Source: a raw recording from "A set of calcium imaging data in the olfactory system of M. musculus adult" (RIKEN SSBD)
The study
In vivo two-photon GCaMP imaging at several levels of the mouse olfactory system, comparing activity during nasal airflow (natural breathing, artificial sniffing or continuous flow) and during odors at several dilutions.

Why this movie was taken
It is one of many trials in the collection, not chosen for what it shows, and may be uneventful. A living, tracheotomized adult mouse; olfactory bulb, mitral/tufted cells expressing GCaMP3 (dendrites in glomeruli, inferred). Odor: carvone, 1:1000 (dilution inferred from the file name). Artificial sniffing, one cycle per 0.6 s (inferred). Stimulus times are not recorded; onset at about 55 s is inferred from sampled trials of the series; offset unknown. Both panels show the same 509 x 509 µm field. Left: fluorescence in gray, lightly smoothed. Right: dF/F against the mean of 48-53 s, 4 µm blur, detector offset not subtracted: black no change, red +30%, yellow +80%, white +150% or more, blue -25%, cyan -50%. 88 frames, 0.429 s apart, 3-frame running mean, from 39.9 to 77.3 s of an 81 s recording. No motion or bleaching correction. Single sniffs are not resolved; fast flicker or banding may be aliasing.

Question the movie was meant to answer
Does fluorescence change during the recording, including around the inferred odor time, and if so where, when and in which direction?

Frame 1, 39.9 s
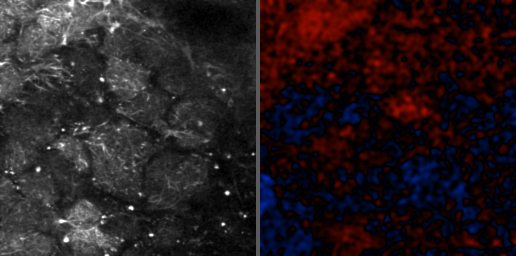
The mitral and tufted cells of this mouse's olfactory bulb send apical dendrites into glomeruli, seen here as rounded territories packed with fine, branching processes and separated by darker gaps, probably filled by periglomerular cell bodies that lack the sensor. From other work, each glomerulus gathers axons from sensory neurons expressing one odorant receptor. Their glutamate depolarizes the dendritic tufts, calcium enters, and GCaMP3 brightens, while local interneurons can restrain the same tufts. Sensory neurons can also respond to airflow itself, so artificial sniffing may drive some glomeruli without odor. The experiment will ask which glomeruli carvone adds to, or subtracts from, that background.

About 15 s before the inferred odor onset, the dendrites are near their later baseline, with only modest differences between glomeruli. One central glomerulus and a region near the upper-left edge are somewhat above their 48-53 s level, whereas a large round glomerulus below centre and the lower-left edge are slightly below it. The confined central patch fits ongoing, glomerulus-specific calcium activity, perhaps airflow-driven. The weak, diffuse elevation across the upper field, extending outside clear glomeruli, could instead be bleaching or tissue drift. One frame cannot separate these.

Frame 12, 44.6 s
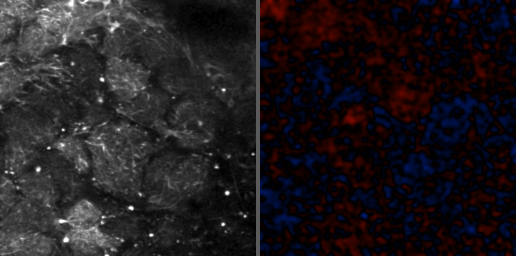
The mitral and tufted tufts are fluctuating weakly and locally, well before the inferred odor time. A patch roughly 40 µm wide, in dim neuropil just above the large central glomerulus, brightens by about 42.5 s, peaks near 43.8 s at roughly 30%, and is already fading. It stays in one place over several frames while its surroundings remain near baseline, so it is probably a calcium rise in a small tuft or group of dendrites, from spontaneous firing or airflow-driven input, though local movement could mimic it in such dim tissue. The large central glomerulus and its lower neighbours rise slightly at 40.8 s and fall back within a second, and the previously noted central glomerulus waxes and wanes. With sniffs unresolved, these flickers may be aliased sniff-locked activity.

The diffuse upper elevation fades by 42.5 s and partly returns near the upper-left edge, making steady bleaching an unlikely explanation; slow activity or tissue movement remains possible.

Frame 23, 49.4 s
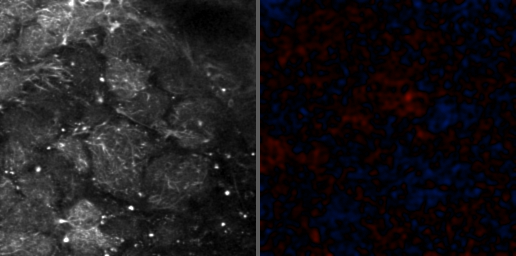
The mitral and tufted tufts keep fluctuating one glomerulus at a time, with no coordinated response before the inferred odor onset. The previously noted central glomerulus stays modestly raised until about 46.3 s, fades, dips below baseline at 48.5 s and is up again at 49.4 s. Its round neighbour, toward the dark edge of the field, has the opposite sign at 44.6, 48.5 and 49.4 s, but both are slightly raised at 46.8 s. Different sniff phases, aliased by the slow sampling, could produce this, as could lateral inhibition; the inconsistent pairing supports neither firmly. The bright lower glomeruli rise briefly at 45.5 s, while the large round glomerulus below centre dips near 46.3 s and recovers.

The small dim patch, already at half its peak, lingers at roughly 10-14% until 45.9 s and is gone by about 46.8 s. The dendritic pattern stays in place, which argues against large tissue shifts. Smaller deviations after 48 s partly reflect the baseline window, not necessarily quieter cells.

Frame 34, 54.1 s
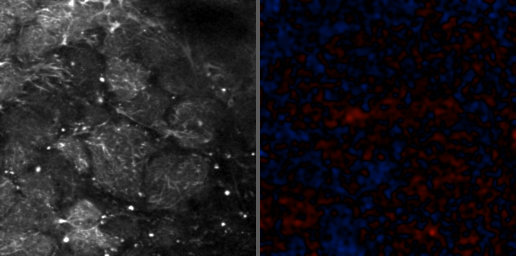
The mitral and tufted tufts are still in their pre-odor state: weak, brief calcium fluctuations, with no coordinated response by 54.1 s, just before the inferred onset. The dim patch above the large central glomerulus rises again at 53.2 s and stays up at 54.1 s. Its return to the same place, about 10 s after its earlier episode, favours a small group of dendrites with recurrent spontaneous or airflow-driven activity, though local movement is not excluded. At 54.1 s a faint elevation extends sideways from it across several glomeruli; aliased sniffing or scan-line noise may contribute.

In the previously noted central glomerulus, the rise narrows at 50.2 s to a spot roughly 10 µm wide that is gone by 51.1 s, possibly one dendritic branch or a shifting bright process. The large central glomerulus is slightly raised at 51.1 s and lowered at 51.9 s, showing no lasting change. Most of this interval defines the baseline, so slow trends are muted.

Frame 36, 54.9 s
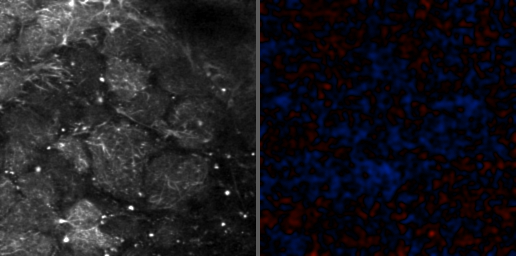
The mitral and tufted tufts show no excitatory odor response by 54.9 s, essentially at the inferred onset; what changes is a weak dimming in some glomeruli. The lower part of the large central glomerulus, already slightly low at 54.1 s, stays low at 54.5 s and is lower and broader at 54.9 s. The dimming ends near its border with the large round glomerulus below centre, which stays near or slightly above baseline. That fits less calcium in one glomerulus's dendrites, through weaker airflow drive or local inhibition. The dip is shallow, similar to earlier fluctuations, and began before the inferred onset, so it cannot yet be called odor suppression.

The glomerulus on the dim side of the central one also falls slightly at 54.9 s. The recurrent dim patch has largely faded by 54.5 s, together with its sideways extension, whose brevity keeps aliased sniffing or scan-line noise likely. The bright lower glomeruli only flicker.

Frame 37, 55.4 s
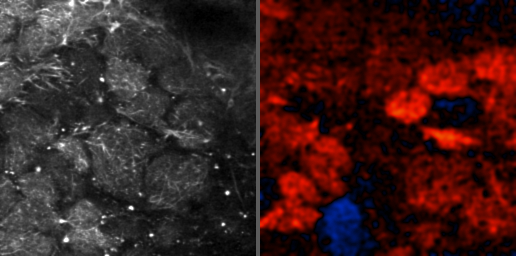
The mitral and tufted tufts now respond in a coordinated, glomerulus-specific way, close to the inferred carvone onset. The previously noted central glomerulus and two dim glomeruli toward the dark edge rise roughly 25-30% with sharp borders, a cluster left of the large central glomerulus about 15-20%, and the large round glomerulus about 12%. This fits carvone-activated receptor axons releasing glutamate onto their own tufts. The averaging probably blunts the true step.

Suppression appears at the same time: the bright lower glomeruli drop about 8%, beyond their earlier flicker. Interneurons recruited by active glomeruli could curb their ongoing activity, but loss of airflow-driven input is at least as likely: in other mice, suppressed mitral and tufted tufts nearly always show a matching fall in glutamate input (PMC8059884). The central glomerulus's round neighbour stays near or slightly below baseline, while fibrous dendrites along its lower rim brighten strongly, suggesting a separate glomerulus or wedge of tuft. The large central glomerulus returns to baseline or just above, so its earlier dip was not the start of odor suppression. The weak diffuse upper rise may be out-of-focus neuropil.

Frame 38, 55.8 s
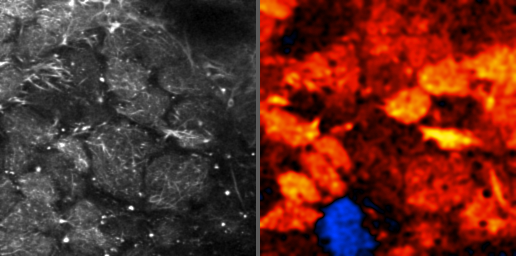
The mitral and tufted tufts are strengthening their carvone response while keeping its glomerular pattern. The central glomerulus and its two dim neighbours toward the dark edge climb to roughly 50-55%, and the fibrous wedge to about 85%, consistent with continuing sensory input and calcium building up in the dendrites. The running mean can spread a sudden rise over three frames, so this steepness is not the cells' true kinetics.

Weaker responders are now clearer: the large round glomerulus below centre, a dim territory beside the upper-left fibrous dendrites, and parts of the upper field reach about 20-30%. The upper rise is now patchy, so some of it is probably local dendritic activity rather than only out-of-focus haze. The large central glomerulus rises only about 12%, and a nearby dark gap hardly changes, arguing against a global brightness change.

Suppression of the bright lower glomeruli deepens to about 17%, fitting growing inhibition or reduced ongoing input. The central glomerulus's round neighbour edges about 10% above baseline, so its dip was not sustained suppression.

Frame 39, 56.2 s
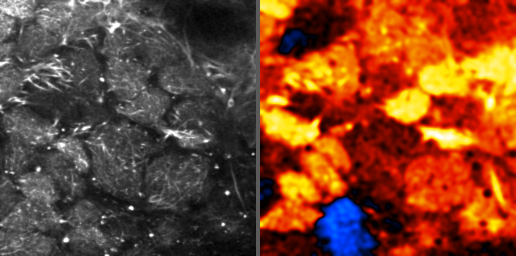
The mitral and tufted tufts are still building their carvone response, probably through repeated sensory input and calcium accumulating faster than the dendrites clear it. The central glomerulus and its two dim neighbours reach about 90-100%, and the fibrous wedge about 130%. A compact spot near the dark edge also reaches about 130%; it coincides with a rounded, stalked profile, possibly a tufted cell body. A thin straight process farther down brightens too, probably a responding dendrite.

The large round glomerulus rises about 33%, and the large central one only about 18%, so strong activation remains selective. The central glomerulus's round neighbour now rises to roughly 25%, from weak late input or out-of-focus light.

Suppression deepens to about 20-23% in the lower field and occupies one compact territory, probably one or two glomeruli. Adjacent glomeruli are excited, so inhibition or loss of ongoing input is local there. A shallower dip appears in part of an upper-left glomerulus, and a barely detectable one at the left edge.

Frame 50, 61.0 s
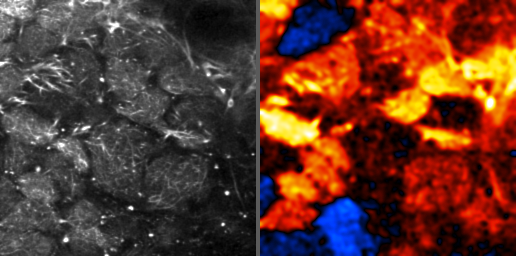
The mitral and tufted tufts pass the peak of their carvone response near 57.1 s and then decline at different rates, while suppression spreads. The fibrous wedge falls from about 140% to 75-80%, the large round glomerulus from nearly 40% to about 20%, and the thin dendrite loses most of its rise by 59.2 s. A glomerulus at the left edge eases from about 125% to just above 100%, and the putative tufted cell body stays close to the 150% display limit. Adaptation of sensory input or growing inhibition probably contributes; unknown odor offset leaves fading stimulation possible.

The large central glomerulus peaks at only about 20%. The central glomerulus's round neighbour falls from about 25% to 10% by 58.8 s while the central one stays bright, so out-of-focus light alone does not explain its earlier rise.

The upper-left dip becomes a whole-glomerulus suppression by 58.0 s, and the lower-left corner joins it, both about 10% down at 61.0 s. The first suppressed territory stays about 20-25% down. This staggered onset fits inhibition recruited at different rates, though loss of airflow-driven input remains possible.

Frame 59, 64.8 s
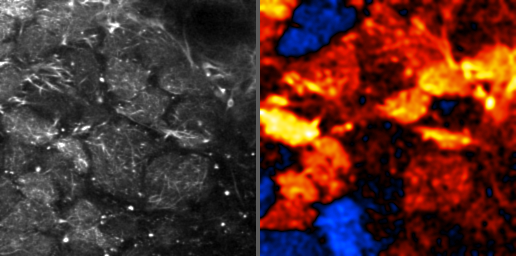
The mitral and tufted tufts are in a slowly declining plateau about 9 s into the response, with excitation and suppression keeping their glomerular map. The central glomerulus eases from about 70% to just under 60%, the left-edge glomerulus from just above 100% to about 93%, and the fibrous wedge and the territory beside the upper-left fibrous dendrites also weaken. The large round one holds near 15-20%. In other work, GCaMP3-type sensors lose their signal at about 1-5 per second when calcium falls (PMC4630588), so this slow decline suggests that the dendrites are still driven. Receptor input probably adapts: after prolonged odor in other mice, reduced tuft responses traced to the sensory neurons (PMC4585128). There is no clear sign of odor offset.

The thin dendrite, down to roughly 30% at 59.2 s, partly recovers to about 45% near 61.8 s, then dims below 20% together with a nearby diffuse patch. They may share intermittent input.

Suppression persists in the same territories. Parts of the large central glomerulus and its round neighbour slip only marginally below baseline, within earlier flicker.

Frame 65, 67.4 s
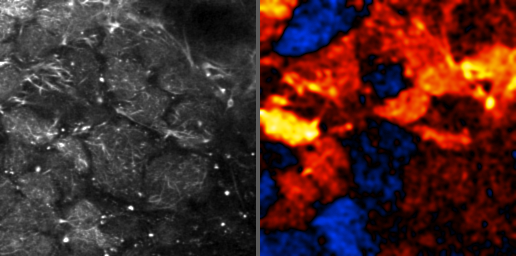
The mitral and tufted tufts hold their plateau until about 67.0 s, then many lose calcium together. The large round glomerulus had already been fading. By 67.4 s it is near 8%, the cluster left of the large central glomerulus drops from about 36% to 23%, the central glomerulus from 50% to 39%, and the fibrous wedge from 50% to 30%. Such a shared drop, after slow and uneven decline, suggests falling receptor input, possibly the start of odor offset. The running mean could hide its true size.

The first suppressed territory recovers slightly, as expected if odor-driven inhibition is easing or airflow-driven input returning. However, the glomerulus just above the central one, until now slightly excited, slips below baseline, parts of the large central glomerulus go slightly negative, and the upper-left suppression broadens. Lingering inhibition or weaker airflow-driven input could explain these dips; a sniff-phase or brightness fluctuation remains possible from one frame. The left-edge glomerulus stays near 84% and the putative tufted cell body near 105%, so the drop is not uniform.

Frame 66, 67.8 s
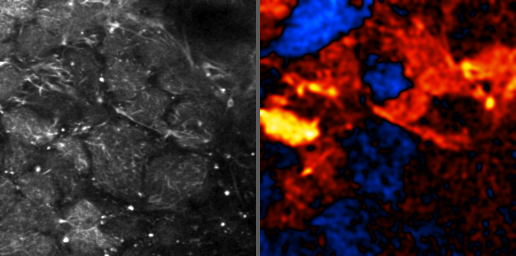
The mitral and tufted tufts keep losing their shared excitation, supporting a fall in carvone-driven input, probably odor offset. The cluster left of the large central glomerulus drops further to roughly 13%, the central glomerulus to 25%, the fibrous wedge and the upper-left territory to about 15-17%, and the large round glomerulus is near baseline. The left-edge glomerulus stays near 84%, unchanged, perhaps because its receptors bind carvone more tightly or its tufts keep firing.

The suppressed glomeruli now diverge. The first suppressed territory and the lower-left corner recover to about 5% below baseline, as if inhibition is lifting or ongoing input returning. Meanwhile the upper-left glomerulus sinks to about 20-25% down, the one above the central glomerulus to about 15%, and the large central one stays mildly negative. Opposite directions argue against a global brightness change and suggest that inhibition, or a loss of ongoing input, outlasts excitation in some glomeruli, though consecutive frames share averaged data. A thin process along the central glomerulus's border now stands out: it brightens as its surroundings dim, so its calcium is probably rising.

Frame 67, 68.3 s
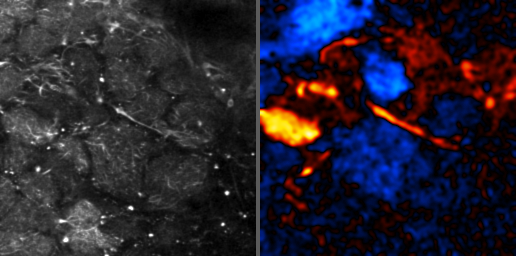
The mitral and tufted tufts are losing most of their remaining excitation, strengthening the case for carvone offset. The central glomerulus falls from about 25% to near baseline and its dim neighbours to under 10%, while the putative tufted cell body halves to roughly 45%. The large round glomerulus is just below baseline. Receptor input has probably fallen sharply, leaving calcium to clear.

Suppression now dominates several tufts: the upper-left glomerulus deepens to about 30-35% and the one above the central glomerulus to about 25%, the large central glomerulus is about 12% down, and the central glomerulus's round neighbour slips below baseline. Lingering inhibition or lost airflow-driven input would fit. The first suppressed territory is near baseline again, so recovery is glomerulus-specific.

The left-edge glomerulus eases to about 74%. The thin border process brightens to about 55-65% as its surroundings fade, and a curved process beneath the upper-left glomerulus emerges. They are probably dendrites whose calcium rises as the odor ends, since bright specks nearby keep their position and nearly their brightness, which leaves little room for a focus shift.

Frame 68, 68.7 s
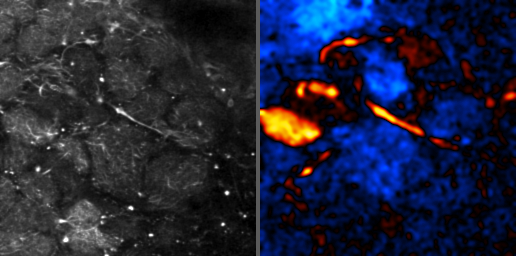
The mitral and tufted tufts have lost nearly all their carvone excitation except in the left-edge glomerulus, which holds at about 70%. A territory in the upper field keeps a faint 10% rise, while the dim glomeruli toward the dark edge are at or just below baseline, and the putative tufted cell body falls to about 20%. This fits calcium clearing after receptor input has dropped.

The upper-left glomerulus stays 30-40% down, whereas the one above the central glomerulus eases a little. Some tufts that carvone excited now undershoot: a small glomerulus in the upper-left corner falls to about 20% below baseline and the fibrous wedge to 13%. The large central glomerulus is about 16% down, against only a few percent in gaps between glomeruli, so these dips are mostly in the tufts. Lingering inhibition or lost airflow-driven input could cause them.

The border process climbs to about 70%, with raw brightness about double its pre-odor level, and the curved process sharpens. Both also brighten at this time in two other carvone trials of the same field, so post-odor calcium in these dendrites is more likely than a chance focus shift; in other mice some neurons around glomeruli respond to odor offset (PMC3578271).

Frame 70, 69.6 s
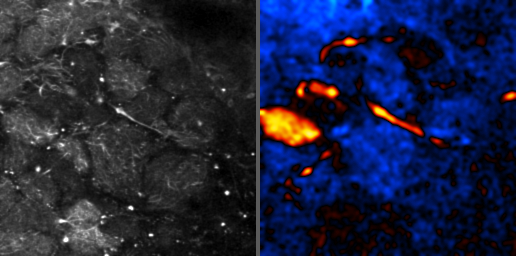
The mitral and tufted tufts are moving from the odor response into recovery, with the deepest suppression now lifting. The upper-left glomerulus eases from about 30% below baseline to roughly 20-25%, and the one above the central glomerulus from about 20% to 12%, both gradually. Inhibition that outlasted the excitation is probably waning, or airflow-driven input is returning. The first suppressed territory, which recovered earliest, stays at baseline. By contrast, the central glomerulus settles about 9% below baseline and the fibrous wedge about 16%, as if their own drive falls under its pre-odor level once carvone is gone.

The last faint excitation in the upper-field territory and the putative tufted cell body disappears, as calcium clears. The left-edge glomerulus eases only to about 65%, over a second after most others collapsed, so slow sensor decay alone is unlikely and its dendrites are probably still driven.

The border process dims to about 55% and the curved process stays near 70%, in place and at different rates, fitting separate dendrites losing calcium better than a shared focus change. The shallow dip across the large central glomerulus persists.

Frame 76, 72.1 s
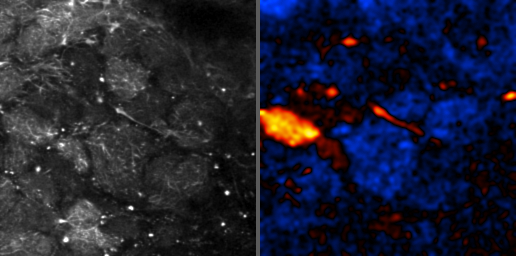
The mitral and tufted tufts are mostly settling back toward baseline, as suppression lifts at different rates. The upper-left glomerulus and the one just above the central one are both near baseline by 72.1 s. The small upper-left corner glomerulus, a separate territory that carvone had excited, stays about 20% below baseline. The large central glomerulus, the central one, its round neighbour and the fibrous wedge stay about 10-15% down, now with clearer borders as their surroundings recover. A persistent undershoot in tufts that carvone had excited fits lingering inhibition, adapted receptor neurons or weaker airflow-driven input.

The left-edge glomerulus holds near 60%, more than 3 s after the others collapsed, favouring sustained input, perhaps from residual odor at sensitive receptors, or prolonged firing within its tuft circuit. The carvone-excited cluster left of the large central glomerulus regains a faint rise of about 10% beside it from 70.4 s, possibly a weak rebound or stray light from that bright neighbour.

The border and curved processes fade gradually, to about 25% and 40%, consistent with decaying dendritic activity.

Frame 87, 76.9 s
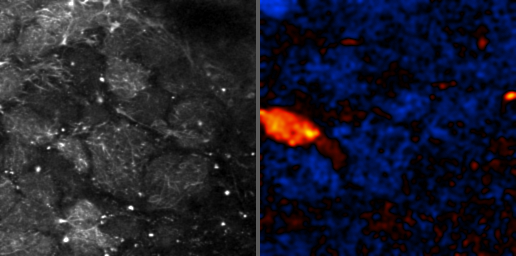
The mitral and tufted tufts are close to their pre-odor state, and the most persistent responder keeps losing calcium. The left-edge glomerulus keeps its full outline but eases from about 60% to roughly 40%, mostly after 74.3 s. Uniform dimming with fixed borders fits slowly falling drive, from residual odor clearing or prolonged tuft firing subsiding; it is too slow for sensor decay alone. In other mice, some glomeruli show glutamate input that returns only slowly to baseline after odor offset (PMC8059884). The cluster left of the large central glomerulus holds a faint rise of under 10% beside it.

The large central glomerulus dips as a sharply bordered unit at 73.0 s, eases by 73.9 s, and dips weakly again at 76.0 s, so its remaining suppression fluctuates, perhaps with aliased sniff-driven input. The central glomerulus, the fibrous wedge and the small upper-left corner glomerulus, all excited by carvone, remain about 10-20% low.

The border process fades almost completely by about 76 s, and the curved process falls to roughly 10%, as waning post-odor activity in these dendrites would predict.

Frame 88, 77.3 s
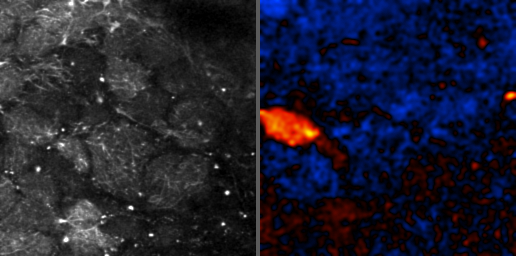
The mitral and tufted tufts show no new response in this last step. They stay near their pre-odor state, with one glomerulus still active. The left-edge glomerulus keeps its outline and a roughly 40% elevation, so its calcium has not returned to baseline about 9 s after the others collapsed. Continued drive from residual odor or prolonged tuft firing remains the likeliest cause, and the recording window closes before its recovery can be seen. The neighbouring cluster keeps its faint rise of under 10%.

The upper field turns a few percent lower and the lower field slightly higher, across glomeruli and gaps alike. That pattern ignores glomerular borders, so it is probably banding from aliased sniffing or movement rather than renewed inhibition and excitation. The small new dip in the upper-left glomerulus is hard to separate from it. The upper-left corner glomerulus, steady at about 20% below baseline, and the central one, about 13% down, were low well before this step, so their undershoot is not part of the banding.

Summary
Mitral and tufted cell dendrites receive odor input glomerulus by glomerulus, while local interneurons can restrain them. From 39.9 to about 54.9 s, the tufts showed only weak, local fluctuations, perhaps spontaneous or airflow-driven. By 55.4 s many glomeruli brightened together, as expected from carvone-activated sensory axons. Most peaked near 57.1 s, the strongest at about 115-150%, then declined slowly to a plateau, probably through adaptation or inhibition. Other glomeruli lost calcium: lower ones from 55.4 s, and an upper-left one clearly by 58.0 s. The large central glomerulus rose at most about 20%, so the response was selective. Between 67.4 and 68.7 s most excitation collapsed, probably after odor offset. Suppression lifted early in the lower field, but deepened to about 30-40% in the upper-left glomerulus and appeared at about 25% in the one above the central glomerulus, lifting by about 72 s. Several tufts, including strong responders, then stayed 10-20% below baseline. The left-edge glomerulus decayed slowly, from about 84% at 67.8 s to 60% near 72 s and roughly 40% at 77.3 s.

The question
Yes. Fluorescence changes in both directions, with a sharp, glomerulus-specific onset between 54.9 and 55.4 s, close to the inferred odor time. Increases occupy central, left-side and dark-edge glomeruli; decreases occupy lower and upper-left ones. The 54.9, 55.4 and 64.8 s frames show this, and 67.4-68.7 s show the collapse. Two other carvone trials of the same field repeat this map and nearly the same timing, so the response is tied to the stimulus cycle rather than to chance activity. Attribution to carvone itself is still partial: stimulus times are missing and no odor-free control was available. Aliased sniffing makes weak dips uncertain, and the uncorrected detector offset makes percentages approximate. Lateral drift stayed below about 0.5 µm and bright specks kept nearly constant brightness, so movement explains little.

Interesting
1. The left-edge glomerulus stayed active about 9 s after the others collapsed, also in both other trials. High-affinity receptors sensing residual carvone, or prolonged firing within its tuft circuit, could sustain it. I am confident of the persistence, not the cause. Vary dilution and odor clearance while imaging receptor-axon calcium or glutamate release alongside the dendrites.

2. Suppressed glomeruli started and recovered at different times, and some deepened as excitation fell, repeatably across trials. This could mean separate inhibitory circuits, or loss of airflow-driven input; elsewhere, suppressed tufts nearly always show reduced glutamate input (PMC8059884), which favours the latter. I am confident of the strong dips, less so of the mechanism. Compare sniffing with no airflow, image glutamate release, and silence short-axon or periglomerular cells.

3. A border process and a curved process brightened as excitation collapsed, mainly at 68.3-69.6 s, then faded over several seconds. They also brightened then in both other trials, more weakly. They could be dendrites of cells firing at odor offset, as some neurons around glomeruli do (PMC3578271). Confidence is moderate: the timing repeats, but an odor-locked focus change is not fully excluded. Repeat with fast volumetric imaging and a calcium-insensitive structural marker.

